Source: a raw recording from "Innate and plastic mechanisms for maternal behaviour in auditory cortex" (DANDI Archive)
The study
The authors imaged calcium in excitatory or inhibitory neurons of the auditory cortex of female mice while playing pure tones, recorded pup distress calls, and calls morphed to be faster or slower. Virgin females can learn to retrieve isolated pups while co-housed with a mother and litter; the study asks how much cortical sensitivity to calls is innate and how much depends on experience.

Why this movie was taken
It is one of many recordings, part of a series following mouse NV115 (C57BL/6 virgin female) from naive baseline through co-housing, with retrieval tested every 12 hours. This session was 48 h before her first retrieval. Prototypical calls (with the most common inter-syllable interval; 51f, p26) and a non-prototypical call (j21) were played; sound times are not stored. One grey panel shows a calcium indicator (type not recorded) in excitatory neurons in vivo; cells brighten as calcium rises with firing. The clip is a 59.14 s excerpt (232 frames, about 0.26 s apart) from a 1220-frame recording, with a 3-frame running mean, light smoothing and fixed contrast (gamma 0.7). No motion or bleaching correction; scale not recorded; orientation may be rotated or mirrored.

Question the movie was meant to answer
Which excitatory neurons, if any, change calcium while prototypical and non-prototypical pup calls are played at this stage of co-housing?

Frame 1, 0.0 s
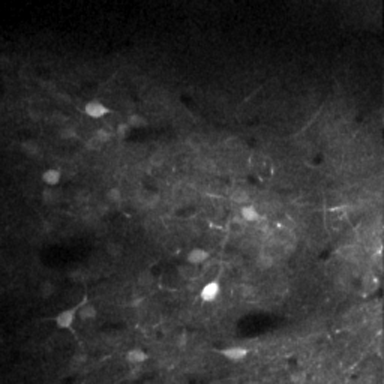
This is a patch of auditory cortex in a living virgin female, where excitatory neurons carry a calcium indicator. When such a cell spikes, voltage-gated channels admit calcium, which the indicator reports as a fast rise and a decay that typically lasts a second or so as calcium is pumped out. Sound reaches these cells through thalamic and local cortical inputs, while inhibition usually keeps their firing sparse. The experiment asks whether calls with prototypical or altered timing recruit particular neurons after some co-housing, before this female has begun retrieving.

About eight somata stand out against a dim felt of dendrites and axons. The brightest sends a thick process away from its body, probably the apical dendrite of a pyramidal cell; another extends several dendrites. Fainter somata lie among them, probably weakly expressing, quiet or slightly out of focus. Unlabelled dark ovals are probably blood vessels, and the scattered bright fragments are probably pieces of dendrite or axon crossing the plane.

One frame cannot separate firing from resting brightness. The brightest soma could be active, but several somata look filled through the nucleus, which in other preparations can accompany heavy indicator expression. I take this as the baseline for each cell, with no call response yet shown.

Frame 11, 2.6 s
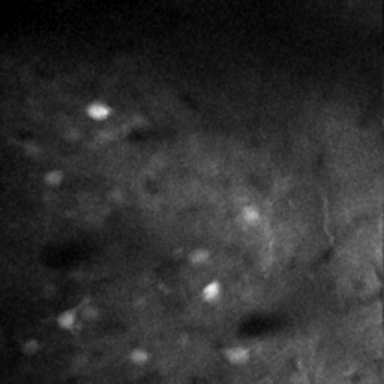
Several neurons change their calcium while the tissue is still steady, and then the cortex itself moves. Over the first two seconds somata and vessel shadows hold position, yet the upper soma brightens by more than half within a second, the multi-dendrite cell brightens by nearly half, and a faint soma below it emerges between 1.5 and 2.0 s, roughly tripling. Another soma loses about a fifth of its brightness in place. Unequal changes at fixed positions fit spikes in some cells and calcium clearance in others. One dendrite-like process on the far side sharpens in the same period and bright fragments fade, as active neurites could.

From 2.3 s the somata shift together. By 2.6 s the brightest neuron has dimmed abruptly and its apical process, like the multi-dendrite cell's arbor, has blurred. Calcium clearance would not displace neighbours together. In behaving head-fixed mice, axial shifts of several micrometres can occur, and they affect submicron structures more than somata (PMC7318612). That last dimming is therefore not evidence about firing. The earlier rises probably are, although no sound time links them to a call.

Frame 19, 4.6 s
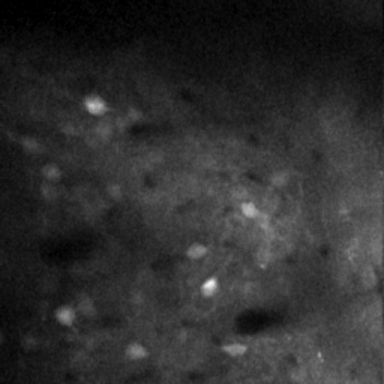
The cortex moves sideways in two phases and probably in depth too, so calcium can be read only cautiously here. From 2.6 to 3.8 s the tissue drifts, and between 3.8 and 4.6 s it swings faster, carrying somata and vessel shadows together by up to about a third of a soma's width. The lower-centre neuron that was brightest at the start and the multi-dendrite cell recover together near 3.1 s, as does a quiet soma between them, which points to the plane returning.

A small branched cell beside the central soma is the best firing candidate. It starts to brighten at about 2.0 s, before the main movement, nearly doubles by 3.6 s with short processes radiating from it, and then fades, leaving a faint soma. Spikes and calcium clearance could do this, but the moving plane could exaggerate both. A curved process with a bright tip appears below the central soma over the same period and may belong to another cell.

The upper soma dims as its outline changes, which movement explains as well as clearance. The lower-centre soma also ends clearly dimmer than at 3.1 s. A weak call response could be hidden here.

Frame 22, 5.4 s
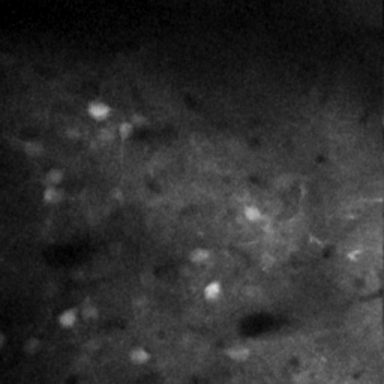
The cortex makes its largest movement and then returns to nearly the same plane, where two neurons are brighter than before. Somata and vessel shadows shift together, and the upper soma looks elongated and double-lobed before becoming compact at 5.4 s. Frame averaging probably blends its successive positions, so the doubling is not a second cell. Quiet somata dim briefly near 4.9 s and recover by 5.4 s, when the vessel pattern also matches the earlier one.

Beside a vessel, a teardrop-shaped neuron becomes distinct by 5.1 s, with a long, thin process leaving its tapered pole. It is probably pyramidal, with a dendrite or axon in the plane. Its soma gains more than half its starting brightness and stays up once its neighbours have recovered, which favours a calcium rise over a changed slice, although the onset during movement leaves some doubt.

The lower cell of a neighbouring pair roughly doubles over the same interval, while its partner fades and only recovers. A common depth change should have restored both, so the lower cell is probably firing. Bright neurites on the far side may be active too, but their thinness makes them sensitive to small shifts.

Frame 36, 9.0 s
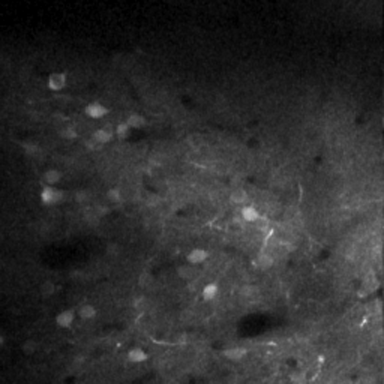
With the tissue steady again, individual neurons show calcium rises and decays. A ring-shaped cell near the upper soma triples in brightness between about 7.2 and 8.2 s and has begun to fade by 9.0 s, while nearby vessels and quiet somata hold constant. A burst of spikes followed by calcium clearance fits this well. Its dark centre is probably a nucleus that excludes the indicator, unlike the filled somata.

The lower cell of the pair keeps rising to about 7.4 s and then declines slowly, while its partner only dims. That selective rise lasts about two seconds, longer than the averaging would blur a single event, so repeated spiking is probable.

Other cells are losing calcium. The teardrop neuron, the upper soma and the lower-centre neuron all fade in place, at different rates, and the teardrop's thin process disappears first, as thin neurites commonly clear calcium faster than somata. The long curved process beyond the central soma fades while a short, thick dendrite brightens beside that soma by 8.4 s. Activity in different neurites could explain this exchange, although a shift too small to alter the somata could contribute. No change can be tied to a call.

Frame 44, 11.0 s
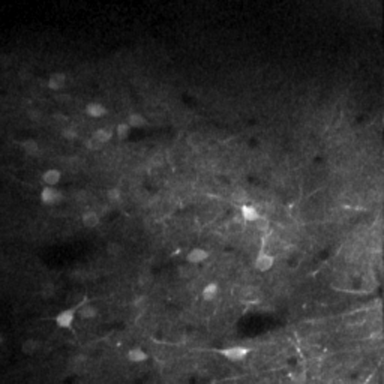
Several excitatory neurons now become active within about two seconds of each other. The multi-dendrite cell brightens from 9.0 s as its arbor reappears, and the central soma rises by about a third between 9.7 and 10.2 s and gains a process. Just before 11.0 s the spindle-shaped soma near the lower vessel begins a steep rise as processes extend from its poles. Vessels and quiet filled somata stay almost unchanged, so a shift in depth is unlikely to explain them all. Calcium filling thin neurites makes dendrites that were already in the plane stand out.

By 11.0 s a ring-shaped soma below the central soma is also becoming distinct, joined to a short trunk, probably its apical dendrite. The thick dendrite seen at 8.4 s followed nearly the same course, but this soma was quiet then, so they may be separate processes. The pair's upper cell starts to brighten as well.

The earlier ring cell continues to dim in place, as calcium clearance after its burst would predict. Near-synchronous rises suggest shared input, from a sound or from spontaneous network activity or arousal. The cells are not exactly simultaneous, and without sound times these cannot be separated.

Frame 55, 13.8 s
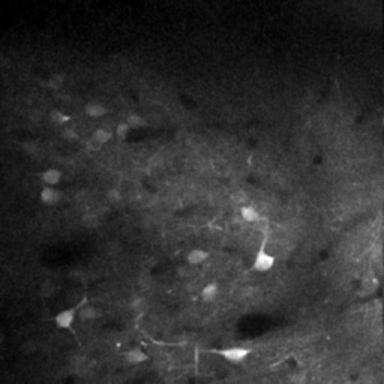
The pyramidal-shaped neuron below the central soma fires strongly, giving the clearest calcium transient so far. Its soma rises about threefold between 11.0 and 11.8 s, together with its trunk, finer basal processes and a long, straight apical stretch, while most neighbouring somata barely change. A burst of spikes propagating back into the dendrites, where it opens calcium channels, fits this well. The trunk passing the central soma supports its being the apical dendrite.

The soma stays near saturation for about two seconds and has only begun to decline by 13.8 s, whereas the proximal trunk has lost more than half of its rise. Thin dendrites, with more membrane per volume, often clear calcium faster than somata. Saturation hides some of the somatic decline, and the prolonged peak may reflect several bursts.

The spindle-shaped cell peaks at about 12 s and fades by roughly a third of its rise, and the upper cell of the pair follows a similar course. These partly shared time courses suggest common drive. Close to the upper soma, a small cell doubles in brightness at about 13.3-13.8 s, with a bright spot at one edge. Without sound times, no response can be assigned to a call.

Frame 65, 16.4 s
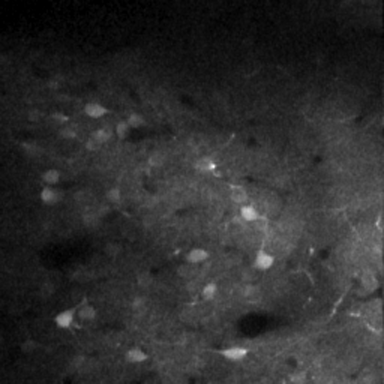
The neurons that fired near 11-12 s are now clearing their calcium. The pyramidal-shaped soma fades smoothly in place, reaching roughly half of its rise by 16 s, and its trunk thins as dendritic calcium falls. The spindle-shaped soma and the pair's upper cell decline over the same period, while quiet somata and vessels stay constant. The pyramidal-shaped cell takes nearly four seconds to fall halfway. In mouse motor cortex, virally expressed GCaMP6s took 1.8 ± 1.1 s (PMC4177405), so further spikes or a strongly buffering indicator may be prolonging this decay. The indicator here is unknown.

One new event stands out. Between 15.1 and 16.1 s a dim soma more than doubles in brightness, most intensely at a spot on one edge, and thin segments light up from it toward the ring-shaped cell above the central soma. The spot could be the base of a dendrite, where calcium rises strongly, or a process from another cell. Its shared onset with the soma and segments favours activity in one neuron.

The upper soma near the upper vessel rises only slightly by 16.4 s. The multi-dendrite cell dims and its arbor fades, as falling calcium would produce.

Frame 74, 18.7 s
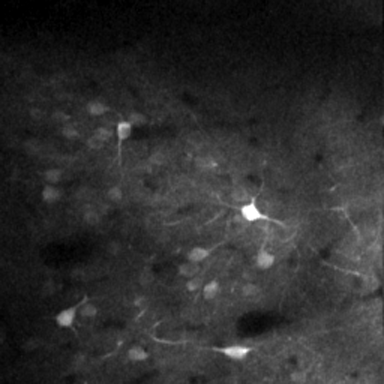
The central neuron fires strongly. Between 17.9 and 18.4 s its soma jumps to saturation and dendrites radiate from it in several directions, while the pyramidal-shaped cell just below continues to decay. A burst of spikes, with back-propagating action potentials opening calcium channels in the dendrites, fits the common onset of soma and branches.

Two other cells join within about half a second. The spindle-shaped neuron rises again from 17.7 s, with its curved process brightening, and the teardrop-shaped neuron beside the upper vessel rises steeply from 18.4 s as its straight process reappears. The cortex shifts slightly sideways from about 18.2 s, but quiet somata hardly change, so the shift does not explain these large, selective rises. It may instead mark a small body movement. In mouse auditory cortex, brief whisking twitches accompany activity in some neurons and can be spontaneous or triggered by sound (PMC13326863). Shared sensory input, arousal or chance could therefore bring these cells together.

The cell with the edge spot loses over half of its rise after its peak near 16.1 s, and its spot fades with it. That is the course expected of calcium clearance. None of the new rises has yet decayed.

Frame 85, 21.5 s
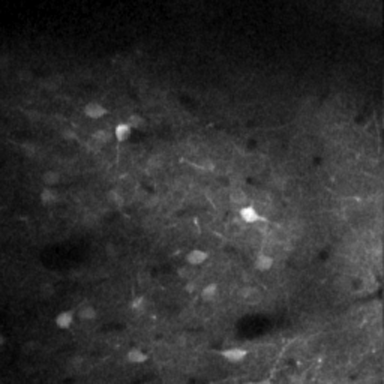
The central neuron keeps a high calcium level for about three seconds after its burst, probably through continued spiking and slow clearance. Its soma stays near saturation, with only slight dimming by 21.5 s, while most of its fine dendrites fade by 19.7 s and leave one stout stub. Dendrites commonly clear calcium faster than somata. Display saturation also hides part of any somatic decline. Before the burst this soma was already bright, so heavy indicator expression may raise its baseline, but it cannot by itself explain the abrupt rise.

The teardrop-shaped neuron beside the upper vessel reaches its peak at about 20.0 s, nearly four times its starting brightness, and then begins to fade as its process thins. The spindle-shaped cell loses most of its second rise and its curved neurite, and the multi-dendrite cell dims with its arbor. Vessels and quiet somata remain constant, so these are probably separate calcium decays.

A long far-side neurite appears by 20.0 s and is fading by 21.0 s, and beaded fibres near the lower far edge, probably axons with varicosities, then become clearer. These may be active fibres, although thin processes are also sensitive to small focus shifts. No call-linked response emerges.

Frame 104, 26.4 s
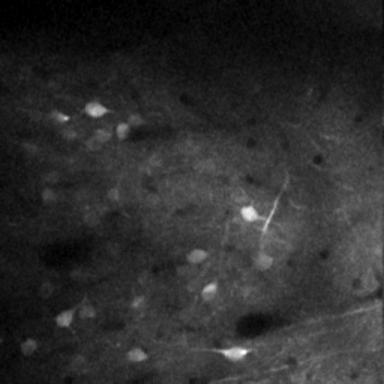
The upper soma, a tapered pyramidal-like neuron near the upper vessel, produces a large calcium rise. It brightens about threefold between 21.8 and 23.6 s as dendrites emerge, while the vessel-side neuron beside it continues to decay. It fades only partly over the next three seconds, so repeated spiking is likelier than one brief burst.

Other neurons fire at different times. A soma near the multi-dendrite cell doubles by 22.3 s and fades again. A small cell beside the upper soma rises almost fourfold between 23.8 and 24.6 s. At the same moment the lower-centre neuron nearly doubles as its long apical process reappears, and it falls halfway in under a second, resembling a brief burst. The central neuron has a small rise near 25 s, and the spindle-shaped neuron climbs steeply by 26.4 s as processes extend from both poles.

A straight dendrite-like segment beside the central neuron brightens from 25.3 to 26.4 s while the pyramidal-shaped soma stays dim. It crosses the course of that cell's trunk at an angle instead of following it, so it probably belongs to another neuron. Vessels and quiet somata remain stable, which makes depth drift a poor explanation for this sequence.

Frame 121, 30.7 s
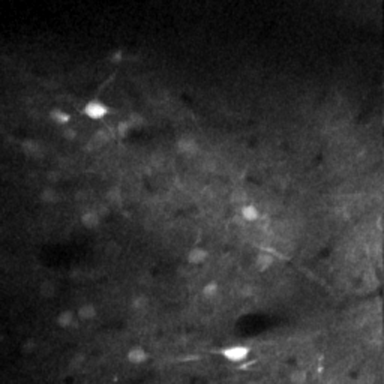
The tapered neuron near the upper vessel fires again, while the spindle-shaped neuron stays strongly active. The tapered soma was decaying until 29.2 s and then more than doubles by 30.7 s, as processes brighten on two sides of it. The adjacent vessel-side soma dims instead. Spikes spreading into the dendrites fit this second rise at the same place. One process runs toward a bright spot visible since about 27.9 s, but the spot lit before this rise and may belong to another neurite.

The spindle-shaped cell reaches saturation by 27.1 s and remains there, with bright processes. Sustained spiking is probable, although saturation hides smaller declines. A ring-shaped soma beyond the large vessel doubles between 27.6 and 28.4 s and loses much of that rise by 30.7 s, a typical calcium rise and decay. The small cell beside the tapered soma rises again near 27.1-27.6 s.

The straight segment near the central neuron fades by 28.7 s, as calcium falls in it, and a different, oblique neurite then brightens nearby. The pyramidal-shaped soma stays dim throughout. Quiet somata and vessels remain unchanged, so these are probably separate events in different cells. No sound time allows any to be called a response.

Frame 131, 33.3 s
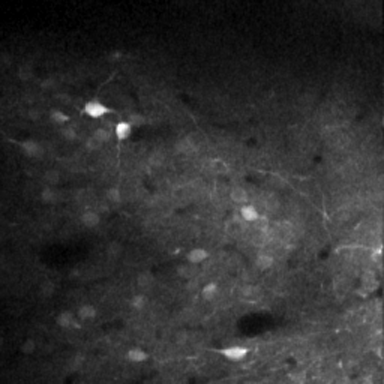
The vessel-side neuron fires sharply. Its soma more than triples in brightness between about 31.0 and 32.0 s as its straight process reappears, while the adjacent tapered neuron, already active, declines a little. Back-propagating spikes that raise calcium in soma and process together fit this well. The soma has lost only a small part of the rise by 33.3 s, so more spikes or slow clearance are prolonging it.

The cortex makes a brief sideways shift at 31.0-31.2 s, just as this rise begins. Nearby quiet somata scarcely change and the vessel-side soma remains bright after the tissue has returned, so the shift is unlikely to have produced the signal. This neuron also rose with the movements near 5 and 18 s. Movement- or arousal-related drive is therefore possible, as is a sound that both moved the animal and excited the cell.

The tapered neuron extends a curved process toward it, but their closeness does not show a synapse. The spindle-shaped cell comes out of saturation and starts to dim. The oblique neurite near the pyramidal-shaped cell is lost by 32.0 s, and long branching far-side neurites appear between 32.8 and 33.3 s, perhaps as active fibres.

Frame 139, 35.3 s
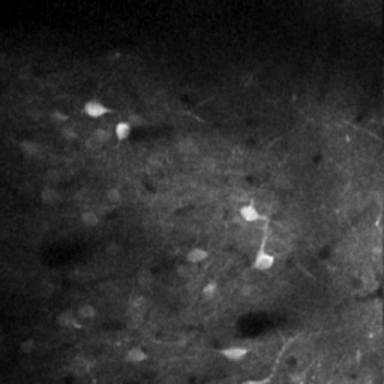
The pyramidal-shaped neuron fires again, with its soma and trunk brightening together. From a faint patch at 34.1 s it becomes a ring with a trunk by 34.3 s and a bright, angular cell by 35.1 s, about two and a half times its starting brightness. Most of the rise takes about half a second, close to the limit set by frame averaging, so a burst of spikes is a good explanation. The same soma, trunk and basal outline brightened together near 11.5 s, as repeated firing in one fixed cell would predict. The darker centre fits a nucleus that excludes the indicator.

The central neuron starts to rise about a second later, at 35.1 s, and gains short dendrites. One meets the trunk in this view, which does not show a synapse. The delay makes the two events successive, so they need not share an input.

The spindle-shaped, tapered and vessel-side neurons all fade in place, at different rates, as their calcium clears, and processes of the last two thin with them. A long curved neurite beside the spindle-shaped cell brightens from 34.6 s although that soma is dimming, so it may belong to another cell. Vessels and quiet somata are steady.

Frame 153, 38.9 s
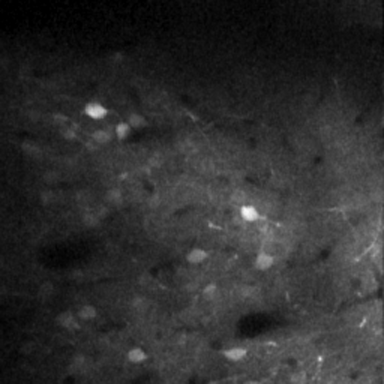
The pyramidal-shaped neuron clears its calcium while the central neuron has two further rises. The pyramidal-shaped soma dims in place, falling halfway about two seconds after its peak, and its trunk fades with it. This is faster than after its longer event near 12 s, as expected if fewer spikes were fired. A bright spot on the trunk at 36.6 s soon fades and could be a local dendritic signal or a branch crossing the plane.

The central soma completes a rise of more than half by 35.8 s, falls back by about 37 s and rises more weakly at 37.6-38.1 s. Repeated short bursts fit this better than constant brightness. At the second rise a dendrite brightens past the trunk toward a bright spot, so it probably crosses the trunk and does not end on it. The faint ring-shaped cell above it keeps nearly the same brightness.

The tapered neuron dips and has a small rise near 37 s, while the vessel-side neuron fades unevenly. The curved neurite near the spindle-shaped cell disappears and other far-side neurites brighten, possibly through activity in different fibres. The steadiness of quiet somata argues against general drift, but no event can be assigned to a call.

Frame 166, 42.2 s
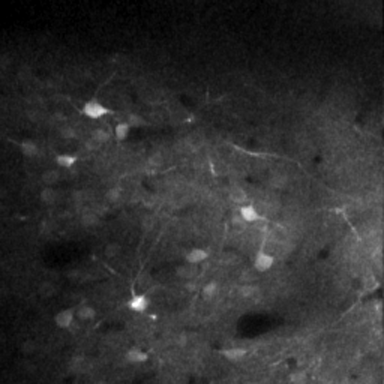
A pyramidal-like neuron near the multi-dendrite cell fires strongly, joined by three other cells. Its soma was a faint patch at about 39.4 s, is distinct by 40.5 s and climbs more than fourfold to near saturation by 42.2 s. A short trunk and two long, thin branches light up by 41.2 s, together with a spot-tipped process. The early fork fits a branching apical dendrite invaded by spikes. The climb lasts almost two seconds, so sustained or repeated spiking is likelier than one brief burst. The multi-dendrite cell rises only modestly, its neighbour stays steady, and no decay is visible yet.

The pyramidal-shaped neuron rises by nearly half between 40.7 and 41.2 s, with a sharper trunk, and starts to fall. A small tapered soma near the tapered neuron brightens about fourfold between 41.5 and 42.2 s. At the same time the tapered neuron itself rises and regains several processes, and a long curved neurite emerges across the field. The spindle-shaped cell continues to dim.

Four cells active within two seconds could share an input, from sound or from spontaneous network activity. Vessels and quiet somata hold constant, making a new imaging plane unlikely, but call timing is unknown.

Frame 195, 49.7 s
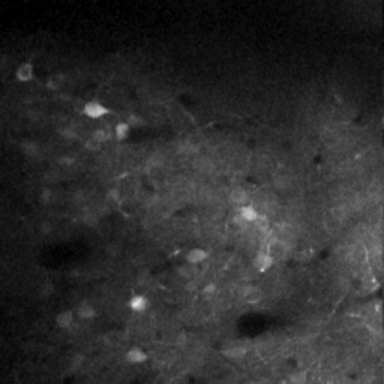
The small soma near the tapered neuron shows a clean calcium decay. After its abrupt onset before 42.2 s it fades smoothly in place, losing half its rise in about three seconds and most of it by 49.7 s. Its outline stays in the same position while the neighbouring tapered neuron follows another course, dimming until about 48 s and then rising again. Slow indicator decay, perhaps with a few extra spikes, explains this better than a change of plane.

The forked neuron stays near saturation until about 45 s, then falls partly and rebounds more than once, while its two long branches fade by 44.8 s. Continued spiking probably holds the soma up as the thin dendrites clear. The pyramidal-shaped neuron has a short rise near 45.1-45.8 s and falls again, and the vessel-side neuron nearly doubles between 46.1 and 46.6 s as its straight process reappears. No comparable tissue shift accompanies this last rise, so movement is not needed for it.

The ring-shaped cell near the upper soma, active near 8 s, nearly doubles again by 48.4 s and then fades. A second ring-shaped soma farther out brightens from 49.4 s. Their dark nuclei exclude the indicator. No change can be assigned to a call.

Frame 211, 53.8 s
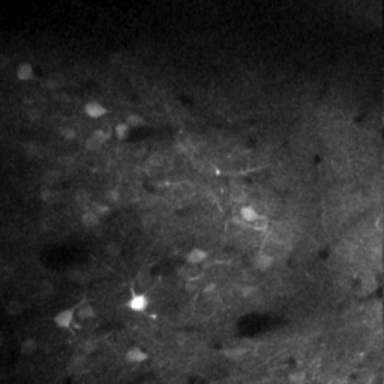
The forked neuron fires again. Its soma changes little until 50.9 s and then climbs back to saturation by about 52 s, as a stub and a spot-tipped process brighten. The two long branches follow and are clearest at 53.0 s. The same fork lit with its previous rise near 41 s, as expected when spikes repeatedly invade one dendritic tree. The branches fade by 53.8 s while the soma stays bright. Thin dendrites often clear calcium faster, and saturation could also hide a partial somatic decline.

The multi-dendrite cell brightens by 50.4 s, dips and then rises strongly by 53.8 s, and its arbor comes and goes with its soma. Its close neighbour stays flat, so the change is selective and probably reflects firing in steps.

The outer ring-shaped soma reaches about five times its resting brightness at 50.4 s and then decays slowly, losing nearly half of its rise by 53.8 s. Long far-side fibres, probably axons, sharpen and fade, and other neurites appear near the central soma, which itself stays at its resting level. Vessels and quiet somata are unchanged. Several neurons are therefore active at different times, but none can be linked to a call.

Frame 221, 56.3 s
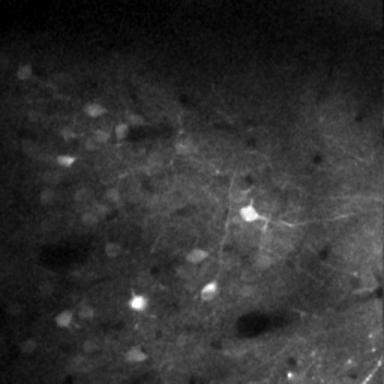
Three neurons fire one after another while the tissue stays still. The small tapered soma near the tapered neuron, which had faded by 49.7 s, rises almost fivefold between 54.3 and 55.0 s and then begins to dim. A second rise and decay in the same place strengthens its reading as a calcium response to spikes.

The lower-centre neuron, brightest at the start of the clip, more than doubles between 54.5 and 55.8 s as its long, straight apical trunk reappears along the course seen at 0.0 s. By 55.6 s its trunk-side pole is much brighter than the rest of its soma. The slice probably crosses cytoplasm there and a nucleus containing less indicator, or less calcium, elsewhere. Its trunk passes close to the central neuron, but this does not show a synapse.

The central neuron holds steady until 55.8 s, then reaches near saturation by 56.3 s as its dendrites brighten, including a long, jointed process. This resembles its burst near 18 s.

The forked neuron loses its spot-tipped process while its soma stays saturated, and beaded fibres, probably axons, brighten far away. Quiet somata are steady, so separate depths entering the plane are unlikely. No call response is resolved.

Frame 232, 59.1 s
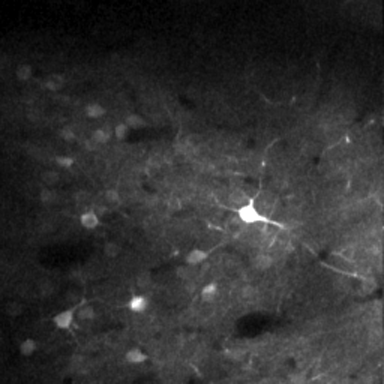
The central neuron sustains its largest calcium rise of the clip. Its soma saturates by 56.8 s and stays there to 59.1 s, as a stout trunk and dendrites on several sides brighten over about a second. A prolonged burst, with spikes spreading into many branches, fits this. The same cell lit a similar tree near 18.7 s. Branches peak at different times, as dendrites of different thickness or local input could. A distal neurite that brightens only from 58.4 s may belong to another cell.

The straight neurite crossing the trunk brightens and then fades. It follows the course of the segment seen at 26.4 s and again crosses the pyramidal-shaped cell's trunk line while that soma stays dim, so it probably belongs to a third neuron.

The lower-centre neuron loses its apical trunk by 56.8 s and dims, and the small tapered soma falls past half of its rise, both as expected of calcium clearance. Late events follow elsewhere: the ring-shaped cell near the upper soma rises again by 57.1 s, and between 58.4 and 59.1 s the ring-shaped soma near the large vessel doubles as the multi-dendrite cell brightens with its dendrites.

Quiet somata and vessels remain stable. No call response can be assigned.

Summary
Excitatory neurons admit calcium when they spike, and the indicator reports this in somata and dendrites. The cortex moves clearly between 2.3 and about 5.6 s, and only slightly near 18 and 31 s. After 5.6 s vessels hold position and several quiet somata vary by only about 4%, while other cells brighten two- to fivefold, mostly within about a second, and fade in place over one to five seconds. Sparse, cell-specific calcium activity is therefore the best explanation. A small depth shift may still alter thin neurites.

Individual neurons fire repeatedly. The pyramidal-shaped neuron rises near 11, 34, 41 and 45 s, the spindle-shaped one near 11, 18 and 26 s, and the central one near 10, 18, 25, 35, 38 and 56 s. The tapered neuron rises near 22, 29 and 42 s, the vessel-side neuron near 5, 18, 31 and 46 s, and the forked neuron near 21, 41 and 51 s. The lower-centre neuron, brightest at the start, rises near 24 and 55 s. Dendrites brighten with their somata and often fade sooner. In another recording of this field, also made 48 h before retrieval, the central, forked, lower-centre and multi-dendrite neurons are active again.

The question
The movie answers this only partly. More than a dozen excitatory neurons change calcium, including those above, the small tapered soma (41.5–42.2 and 54.3–55.0 s), the cell with the edge spot (15.1–16.1 s) and several ring-shaped cells. Their changes are selective: at 38.9 s the multi-dendrite cell is faint while its neighbour is unchanged, and at 59.1 s the central neuron is saturated while the filled soma between it and the large vessel looks as before. Some rises cluster, near 10–12, 18 and 41–42 s, which suggests shared drive.

Without sound times none of these can be called responses, and prototypical and non-prototypical calls cannot be compared. Spontaneous firing or movement-related input would look the same. One session also cannot show an effect of co-housing.

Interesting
1. Three of the vessel-side neuron's four rises, near 5, 18 and 31 s, coincide with tissue displacements, but the one near 46 s does not. Mouse auditory cortex contains neurons modulated by brief body and whisker twitches, which sounds can also trigger (PMC13326863). The neuron may follow movement or arousal, or a sound may drive both. Confidence is low, because the events are few and the first overlaps strong motion. Video of the face and body with sound times would test it.

2. A straight neurite beside the central neuron brightens near 26 and 57 s while the pyramidal-shaped soma stays dim. It crosses that cell's trunk at an angle, so it is probably another neuron's dendrite and not a local event in the trunk. I am moderately confident. A depth stack to trace the process to its soma would settle it.

3. Two filled somata, including one between the central neuron and the large vessel, barely change, but so does a ring-shaped cell above the central neuron, and several filled cells are very active. Filling alone therefore does not predict silence here, although nucleus-filled neurons were less responsive in another cortical study (PMC9699699). The central neuron's high baseline and display saturation also make its fractional rises look small. Confidence is moderate. Comparing nuclear-to-cytoplasmic ratio with tone-evoked responses and decay times would test this.

